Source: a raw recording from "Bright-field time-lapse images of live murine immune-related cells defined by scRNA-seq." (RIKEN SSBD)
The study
Single live mouse cells were filmed in bright field (Nikon Ti2-E, 20x objective), then isolated by an automated cell picker and profiled by single-cell RNA sequencing, which gave each cell its type. One set covers three cell lines (T cell, leukemia, hematopoietic progenitor); the other covers primary peripheral blood mononuclear cells (CD4+ T, CD8+ T and B cells).

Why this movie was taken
It is one recording of many in a collection pairing label-free movies with sequencing-based cell types, and was not chosen for any event. The target is one primary blood B cell; any other cell in view is of unknown type. No treatment, stimulus or control is recorded; medium, temperature and substrate are unknown. Greyscale transmitted light, one focal plane: brightness is optical contrast and depends on focus, not a reporter. 30 frames, 1 min apart, 0 to 29 min. The field is 32 x 32 µm, enlarged 4x to 400 x 400 px (0.08 µm per pixel; original 0.32 µm), with fixed contrast and no frames dropped or averaged. The crop appears re-centred on the target (inferred), so travel cannot be read from its position, and neighbours or debris may shift because the crop moves.

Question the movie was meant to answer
What do the outline, size, internal texture and surroundings of this B cell look like over 29 min, and does any of it change?

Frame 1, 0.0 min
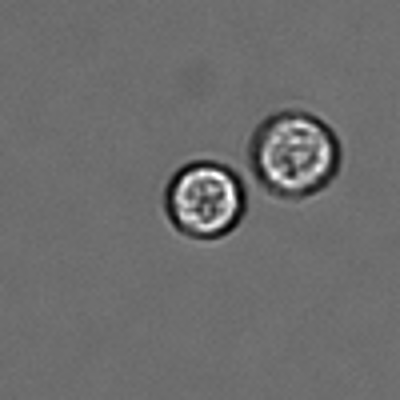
The target is a primary blood B cell, identified by later sequencing, and it starts in a rounded, unpolarised state. Its outline is smooth and nearly circular, about 6.5 µm across to the outer edge of the dark rim, which suits a small resting lymphocyte. No lamellipodium, trailing uropod or bleb breaks the outline. In lymphocytes generally, cortical actin and myosin under the membrane keep a suspended cell round, while chemokine or antigen-receptor signals can reorganise that cortex for crawling or spreading.

A nucleus fills most of a resting B cell, leaving a thin shell of cytoplasm, so the mottled interior probably reflects clumped heterochromatin overlaid by a few organelles. Bright field cannot separate these, and the bright inner ring is largely refraction by a spherical cell.

A neighbour of unknown type, slightly larger at about 7.3 µm, lies roughly 1 µm away. Medium separates the two rims, so no contact is visible in this plane. It is also round, with a coarser interior and an unevenly thick rim that may reflect a different height or focus.

With no recorded stimulus, the movie tests whether the B cell stays quiescent or changes shape, texture or contacts. The intact, sharp border suggests a viable cell but cannot prove it.

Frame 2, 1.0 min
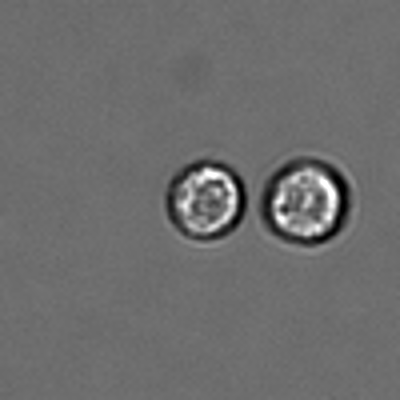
The B cell stays round, unpolarised and nearly in place, while its neighbour is the one that moves. The neighbour shifts about 3.9 µm relative to the B cell in one minute, swinging past it by roughly a third of a right angle while the gap stays near 1 µm. Measured against a faint out-of-focus smudge beyond the pair, the neighbour travels nearly 5 µm and the B cell less than 1 µm. A crawling lymphocyte could match that speed, but neither cell shows a leading edge or uropod. Thermal motion of an unattached cell this size is of similar magnitude, and slight flow could add to it. The constant gap might be chance or an unseen tether.

Both interiors now present a different pattern. In the B cell, a greyer region, possibly the nucleus, sits off-centre toward the neighbour, with a brighter, broader margin opposite. Its outer diameter is unchanged, so tumbling of the whole cell or a focus shift is likelier than reorganised chromatin. The neighbour's darker, more even rim also suits a change in height or tilt.

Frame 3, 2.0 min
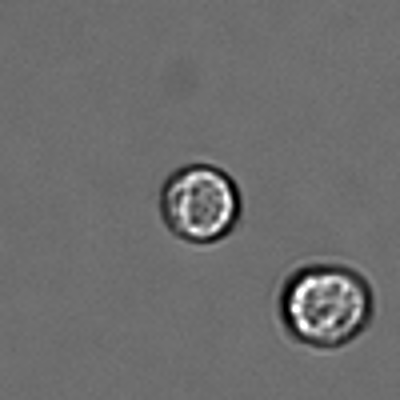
The B cell stays round, unpolarised and in place, about 6.5 µm across, while the neighbour drifts away, so the two are probably not firmly bound. Their gap widens from about 1 to 6 µm, which weakens the tether idea. Against the smudge, the neighbour moves about 8 µm in the minute, on nearly the same heading as in the minute before, so it is passing the B cell in a fairly straight line rather than circling it. That is fast for crawling B cells, though T cells in lymph nodes average more than 10 µm/min [PMC4865483], and no leading edge or uropod appears. It is large for thermal motion alone, so flow past a B cell that is held more firmly is also possible.

The B cell now shows a clearer oval, greyer domain, probably its nucleus, with a granular crescent opposite that could be the organelle-bearing cytoplasm. The crescent lies on the same side as the broad margin a minute ago, so the cell probably kept roughly its orientation while tilting or changing focus slightly. The neighbour looks mildly oval with a new interior pattern, which suits rotation of a not-quite-spherical cell, though slight deformation remains possible.

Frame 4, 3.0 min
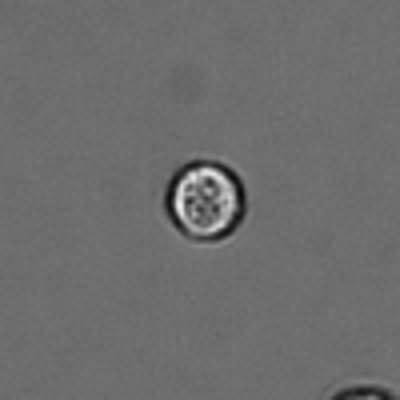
The neighbour keeps leaving and the B cell stays put in form and place, so the pair now looks like two independent cells. Their gap has grown from about 6 to roughly 15 µm, assuming the neighbour, now mostly out of view, kept its size. Against the smudge, the neighbour covers about 10 µm in this minute and holds nearly the same heading for a third minute, while the B cell's own offset changes by only about 0.6 µm. That favours directed motion over thermal wandering. Crawling is plausible, but flow past a held B cell still fits, and too little of the neighbour is visible to check for a leading edge or uropod.

The B cell remains round, about 6.5 µm across. Its side crescent has gone, leaving a mottled oval inside a more even margin. The cell probably rolled, bringing the organelles over or under the nucleus. The dark spots could be organelles or clumped heterochromatin, and a focus change could also contribute.

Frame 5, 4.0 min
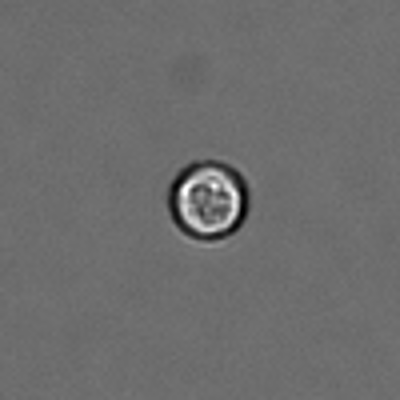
The B cell remains round and unpolarised at about 6.4 µm across, with no protrusion, so its cortex still holds a resting shape now that the neighbour is out of view. The neighbour was already at the border of view, so its exit needed only about 1 µm of further travel and says nothing about its speed or how it moves.

Inside the B cell, the separate dark spots give way to a coarser, lobed grey region, probably the nucleus, with a small bright spot near its edge. That spot could be the one seen nearer the centre a minute ago, now about 0.6 µm farther out, which would fit continued rolling; it might be a vesicle or lipid droplet, or simply refraction. The darker, more even rim suggests a slight height or focus change also contributes, so chromatin remodelling is not needed. The out-of-focus smudge is now about 1 µm farther away; if it is fixed, the B cell itself drifted slightly, well within passive motion.

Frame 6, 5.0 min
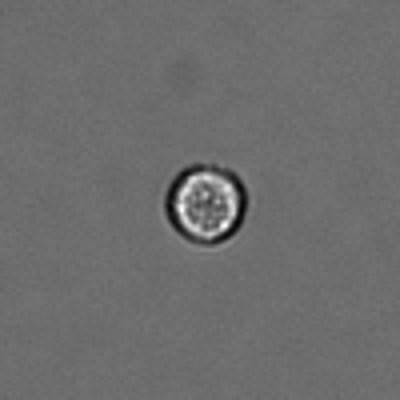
The B cell stays round and unpolarised, and only its interior view changes, so it probably keeps reorienting in place. The lobed grey region has become a rounder, more central, finely mottled disc, probably the nucleus seen from another angle or focal level, with an evener margin carrying several bright flecks that could be organelles.

If the bright spot is the same one, it has moved about 0.6 µm back toward the centre, undoing its earlier outward shift. That weakens my reading of continued rolling and favours rocking or small focus changes. Thermal motion could turn a freely suspended sphere this size by some 40° about an axis in a minute, more than this needs. Such a sphere would also wander up to about 4 µm in that time, whereas this cell's spacing from the smudge changes by only about 0.3 µm, so the cell may be resting on or loosely held by the floor.

The outer diameter, about 6.6 µm, is unchanged within measurement error. The rim thins slightly at one point on the side facing the smudge, but nothing protrudes, so uneven focus is likelier than a ruffle. Nothing suggests crawling.

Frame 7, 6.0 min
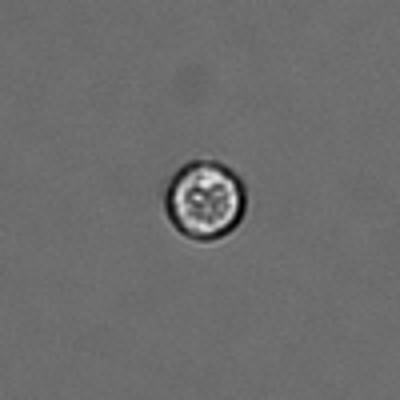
The B cell remains round and unpolarised at about 6.5 µm across, while its interior probably turns or shifts in focus again. The mottled disc now looks heart-shaped, with a bright patch in a notch facing the smudge. If this is the nucleus, the notch could be a shallow indentation. In resting lymphocytes the centrosome is tethered to the nucleus [PMC4802043], and such a hollow often holds it with the Golgi, but bright field cannot identify either here. The grey region was lobed at 4 min and rounder at 5 min, so a reversible change of view explains the sequence more easily than repeated nuclear remodelling.

Two bright spots could now be the one I followed earlier, each requiring a shift of about 0.7 to 0.8 µm, so that spot alone does not establish rocking.

The rim facing the smudge is still somewhat faint, as in most frames so far, but it is regular again and carries no protrusion, which supports an optical effect over a ruffle. The smudge lies about 1 µm nearer. It shifts in step with the grain of the background, so it is part of a fixed backdrop, and the change is a small displacement of the cell or stage rather than drift of the smudge.

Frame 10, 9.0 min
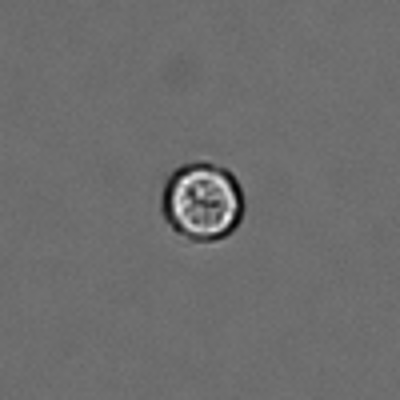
The B cell remains rounded and unpolarised at about 6.5 µm across, and by 9 min it has probably turned as a whole. The notch seen at 6 min is gone a minute later, when the grey region is off-centre with a dark curved edge. At 8 min a dark diagonal band crosses the disc, and at 9 min a similar band and its neighbouring patches lie about 40° farther counterclockwise around the cell centre. If they are the same structures, clumped heterochromatin or overlying organelles have kept their arrangement while the cell turned, by about as much as thermal motion would turn a free sphere of this size. This argues against nuclear remodelling over that minute.

At 9 min the border shows a shallow nick facing roughly toward the smudge and a small step on the opposite side. Both are about one original pixel in size, so they could be small membrane folds or uneven focus; only persistence would favour real cortical activity.

The B cell's offset from the fixed backdrop grows by nearly 2 µm, then partly returns. A back-and-forth change suits jitter of a cell held in place, or of the stage, better than crawling.

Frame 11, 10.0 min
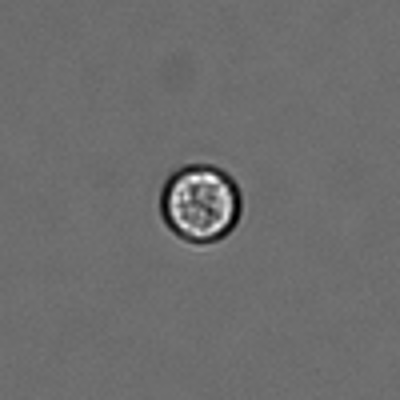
The B cell stays round and unpolarised at about 6.5 µm across, and it has probably turned partly back. The dark patch and dark band inside the grey disc, probably the nucleus, reappear together, both shifted clockwise by roughly 25 to 30° around the cell centre, which undoes much of the counterclockwise turn of the minute before. Clumped heterochromatin or overlying organelles have therefore probably kept their arrangement while the cell rocked, well within thermal turning for a sphere this size. Two new bright patches in the margin and changes in the finer mottling still need some tilt or focus change.

The nick and small step in the border are gone, leaving a smooth rim. They therefore give no sign of sustained cortical activity, although a brief membrane fold cannot be excluded. The cell's spacing from the smudge changes by only about 0.2 µm, so it turns without travelling and crawling gains no support.

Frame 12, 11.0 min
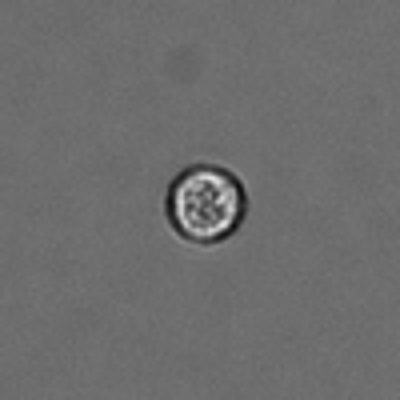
The B cell stays round and unpolarised at about 6.5 µm across, while its interior presents yet another view, probably through tilt plus a small focus change. A bright wedge now cuts into the grey disc, the probable nucleus, roughly 70° clockwise from the direction of the smudge. It resembles the notch seen at 6 min. If it is the same shallow nuclear indentation, the cell has turned it back into view; a patch of overlying cytoplasm would look similar.

The dark band from a minute ago is not recognisable among the new looping patches, so the in-plane rocking of the last two minutes gives way to a different kind of change, such as a roll out of the plane. The rim is also less dark, which favours a contribution from height or focus over rearranged chromatin.

Slight corners appear on opposite sides of the border, but they are about one original pixel in size and give no firm sign of cortical activity. The cell's offset from the smudge changes by only about 0.6 µm, so it still keeps its place.

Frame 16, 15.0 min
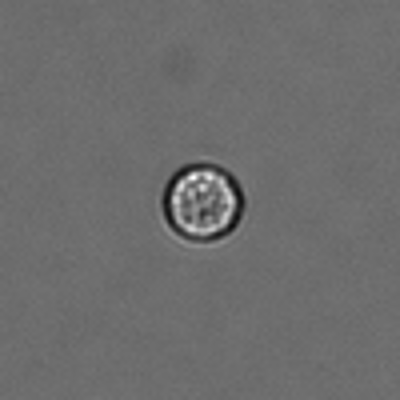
The B cell is still in a resting, unpolarised state at about 6.5 µm across, though its border was briefly less regular before recovering. At 12 min the rim breaks on the side away from the smudge, beyond the faintness that side usually shows. At 13 min a clearer nick, a few tenths of a micrometre deep, appears on the side nearer it, and by 14 min both are gone. Such marks have now come and gone several times, so short-lived membrane folds or local cortical flexing are a fair possibility. Lymphocytes generally carry dynamic microvilli, 0.1 µm to several micrometres long [PMC7516127], but tilt or focus could look the same.

At 13 min only, a faint, strongly defocused ring about 10 µm wide enters the edge of view beyond the smudge. It is probably another cell or particle passing well out of the focal plane. Objects in the medium are therefore still moving while the B cell keeps its place: its offset from the fixed backdrop shrinks by about 1.5 µm and then returns.

Inside, the bright wedge does not last. By 14 min the grey disc, probably the nucleus, sits off-centre with a bright margin opposite, somewhat as at 2 min but facing another way, and by 15 min it is broad and central again. Tumbling or refocusing explains this more easily than nuclear remodelling.

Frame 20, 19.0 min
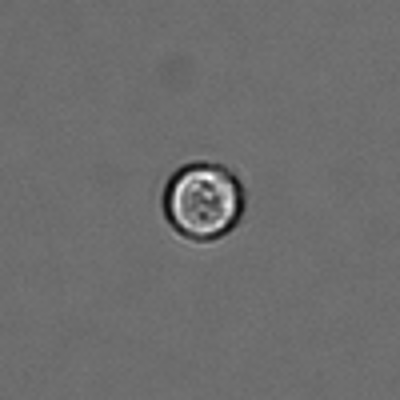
The B cell remains rounded and unpolarised at about 6.4 to 6.5 µm across, but it probably carries a small surface irregularity. At 16 min the rim is uneven on the side away from the smudge, with faint material just outside. At 17 min a break about 1 to 1.5 µm wide, the clearest so far, lies some 45° farther clockwise with slightly out-turned edges. It has closed by 18 min, and by 19 min the rim is thin on the side nearer the smudge.

Either the cortex forms brief folds or small blebs at changing sites, or one lasting fold, bleb or attached particle moves in and out of plane as the cell tumbles. Disappearance therefore need not mean retraction. From 16 to 17 min the interior gives no recognisable turn to match the shift of the mark, so carriage by rotation is not demonstrated. The intact rim at 18 min argues against lasting rupture.

The interior, looped and off-centre at 18 min, is a compact central disc a minute later, consistent with tumbling plus focus change. The cell's offset from the fixed backdrop changes by up to 2 µm but reverses, giving no evidence of crawling.

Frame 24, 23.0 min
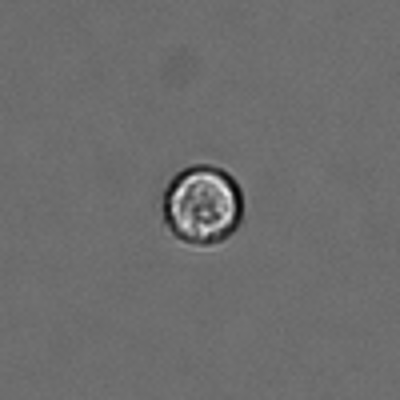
The B cell stays rounded and unpolarised at about 6.4 µm across, but its surface now carries something more substantial than rim thinning. The border closes by 20 min. At 21 min faint material extends about 0.6 µm beyond a weakened stretch of rim, roughly 45° counterclockwise from the direction of the smudge. By 22 min the visible projection is gone, leaving an uneven rim some 35 to 40° farther counterclockwise, which is still faintly visible at 23 min while finer flecks appear along the border farther round.

A lasting fold, microvillus cluster or attached particle carried by a turning cell would fit this sequence; a small bleb that retracts, followed by new folding, would too. The size and brevity do not suggest a lamellipodium.

Inside, a bright spot beneath a dark band is recognisable at both 22 and 23 min, with the whole pattern turned only about 15° counterclockwise. Orientation and focus were therefore probably nearly steady for that minute, making a focus artefact less likely for the lingering rim unevenness. The cell's offset from the smudge changes by only 0.3 to 0.7 µm per minute, giving no sign of crawling.

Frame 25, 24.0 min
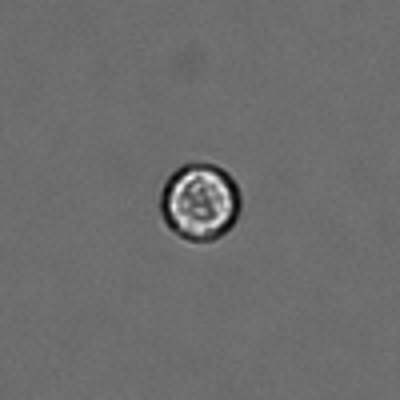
The B cell remains rounded and unpolarised at about 6.4 µm across, and part of its surface irregularity has smoothed out while its interior held nearly the same orientation. The bright spot beneath the dark band is recognisable for a third frame, shifted by only about 0.2 µm and now broader, with a dark arc beyond it. Brownian turning can be small by chance over two minutes, so this does not show that the cell has attached.

Because the cell hardly turned, tumbling poorly explains the loss of the uneven rim seen at 22 and 23 min. A small membrane fold that flattened fits better, although the crisper, more even rim and interior also suggest a slight focus change that could hide it. On the side away from the smudge the rim is still faint, but it has been faint there in most frames, so this is probably uneven illumination or focus rather than a remaining fold.

Nothing projects beyond the border, and the cell's offset from the smudge changes by only about 1 µm, giving no sign of crawling.

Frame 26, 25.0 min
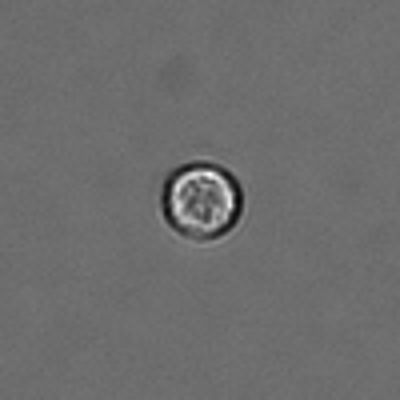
The B cell remains rounded and unpolarised, about 6.4 to 6.5 µm across, with no new surface structure, while its interior changes. On the side away from the smudge the rim is greyer over roughly 2 µm, with a smooth outer edge and nothing projecting. The rim has been faint on this side in most frames, and the neighbour's rim was also faint on this side at 0 min, so uneven illumination or focus explains most of it. A shallow membrane fold or slight flattening of the cortex is possible but not needed.

The dark band is no longer recognisable. Branching dark patches now cross the grey disc, probably the nucleus, and a smaller bright spot near the earlier one could be the same structure. If so, a slight tilt or focus change explains more than a large turn; otherwise the cell has resumed tumbling.

The smudge lies about 1 µm nearer, within the earlier back-and-forth jitter, so crawling gains no support.

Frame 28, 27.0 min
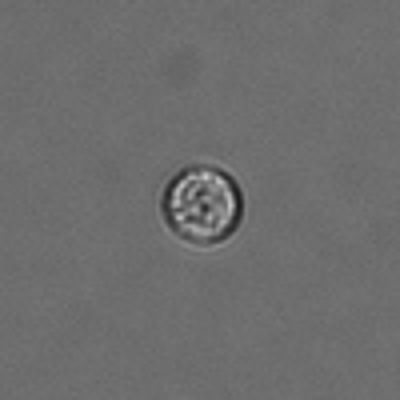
The B cell stays rounded and unpolarised at about 6.5 µm across, but at 26 min a small surface projection briefly shows again. Faint, finely structured material reaches about 0.6 to 0.7 µm beyond an interrupted rim, roughly 105° counterclockwise from the direction of the smudge. By 27 min nothing projects there, but the rim is paler all round, so a focus shift could be hiding the structure.

Its size is close to that of the projection at 21 min, which modestly favours one lasting fold, microvillus cluster or attached particle being carried in and out of plane. A bleb that retracts within a minute remains possible. At 27 min dark streaks lie just inside the same border and could be the structure turned over the cell face, though organelles would look similar.

The probable nucleus is a compact disc at 26 min, then a coarse pattern with a dark spot near the centre. With the rim paler, turning plus a focus shift is likelier than chromatin remodelling. The cell's offset from the smudge changes by about 0.7 µm, with no sign of crawling.

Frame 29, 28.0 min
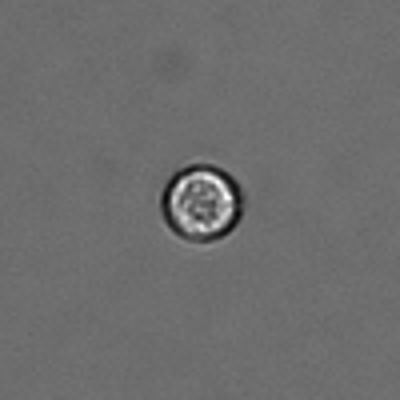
The B cell remains rounded and unpolarised at about 6.4 µm across, while the image of its interior sharpens into a central disc inside a broad, bright margin. The disc spans about 3.5 µm, small for a nucleus that normally fills most of a resting B cell, and only slightly less than a minute ago. With the rim also much darker and crisper, a height or focus change, perhaps with some turning, fits better than nuclear shrinkage. The disc has kept nearly this diameter through most changes of its pattern, so its edge may be partly refraction by the round cell and should not be read as the nuclear border.

The dark streaks under the border at 27 min are gone. A narrow break, under 1 µm wide, now interrupts the rim about 100° clockwise from the direction of the smudge, nearly opposite the 26 min projection. Faint material barely passes the border there. A tumbling surface structure or a new small fold could produce it, but it is too slight to distinguish from optical unevenness.

The cell's offset from the smudge changes by about 0.7 µm, mostly sideways, so crawling gains no support.

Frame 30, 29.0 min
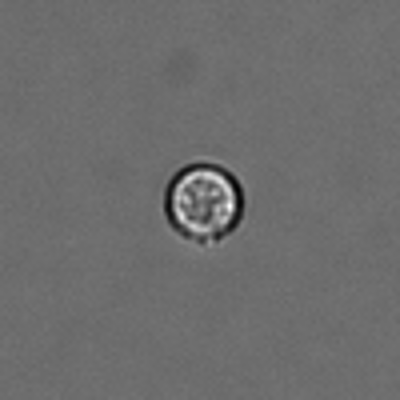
The B cell ends the movie as it began, rounded and unpolarised at about 6.4 µm across, but a distinct surface irregularity shows again. The narrow break seen at 28 min has closed, and the rim on the side opposite the smudge, about 75° farther clockwise, is now broken into dark pieces over roughly 2 µm with a bright gap between them. The loss is well beyond the usual faintness of that side. These pieces barely pass the cell's outline, so this is no lamellipodium. A fold or attached particle carried by a turning cell, or new local folding or a small bleb, remains possible.

Inside, the disc keeps nearly the same size, about 3.7 µm, but its pattern is replaced by branching dark patches and several bright spots. The rim elsewhere is about as dark as before, so turning probably contributes more than refocusing this time.

The cell's offset from the fixed backdrop changes by about 0.7 µm. Over 29 min that offset has jittered by about half a micrometre along each axis, with little net travel, so the cell has stayed in place instead of crawling or diffusing freely. It shows no lasting growth, spreading or polarisation, consistent with quiescence, though one focal plane cannot exclude brief cortical activity.

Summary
The B cell stays in a rounded, unpolarised state throughout, about 6.4 to 6.6 µm across, consistent with a resting lymphocyte. In lymphocytes generally, a tensioned actomyosin cortex maintains this shape, and chemokine or antigen-receptor signals can reorganise it for crawling or spreading; here no leading edge or uropod develops. Two other B cells in the same collection elongate and extend projections from minute to minute, so such changes would have been visible. A neighbour of unknown type starts about 1 µm away, passes in a nearly straight line at about 5, 8 and then roughly 10 µm per minute, and is out of view by 4 min, so no lasting bond is evident. The B cell itself stays in place, jittering by about half a micrometre along each axis against the fixed backdrop.

The B cell's interior presents a new pattern in most frames. From 8 to 10 min one pattern turns about 40° counterclockwise and then about 27° back, and from 22 to 24 min a pattern holds with only about 15° of turning, so the cell probably rocks and tumbles in place. Turning and focus shifts explain the texture better than nuclear remodelling. Its border is repeatedly interrupted from 12 min on, with faint material outside at 21 and 26 min and a broken rim at 29 min. Cortical folding, small blebs or a carried particle could each produce these marks.

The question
The movie answers partly. It is clear on outline and size: the B cell is nearly circular, and its diameter at 0, 4, 11, 24 and 29 min is unchanged within measurement error, with no sustained growth, spreading or polarisation. Its surroundings also change clearly: the neighbour present at 0 min is gone at 4 min, and a strongly defocused ring, probably a cell or particle out of plane, enters the edge of view at 13 min only.

Local border changes are visible (17, 21, 26 and 29 min), but their cause is unresolved. The faint rim on the side away from the smudge is mostly optical, since it recurs through the movie. Internal texture changes visibly, yet one focal plane cannot fully separate rotation, focus and real reorganisation, or identify nucleus and organelles. A quiescent cell fits the evidence, but quiescence and viability are not proven.

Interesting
1. The border marks become more conspicuous in the later half. They could be microvillus clusters, small blebs or an attached vesicle or platelet. I am fairly sure the larger marks are real, but unsure of their identity. From 23 to 24 min the rim smooths while the interior hardly turns, which favours a change in the membrane itself at least once. Fast three-dimensional imaging with membrane, actin and platelet markers would distinguish the causes.

2. The B cell turns but does not travel. Its spread of positions is no wider after 18 min than after 1 min, and the memoryless jitter could be mostly the stage. A free sphere this size would wander up to about 4 µm in one minute and more than 10 µm in 29 min. Loose tethering or settling into a depression would allow turning without travel, and would also explain why any flow that carried the neighbour left this cell behind. I am fairly confident that it is held, but not of how. Tracking against beads fixed to the floor, on adhesive and non-adhesive surfaces, would test it.

3. The notch or wedge at 6 and 11 min could be a nuclear indentation holding the centrosome and Golgi; in resting lymphocytes the centrosome is tethered to the nucleus [PMC4802043]. Confidence is low, because overlying cytoplasm looks similar. DNA, centrosome and Golgi labels in three dimensions would settle it.

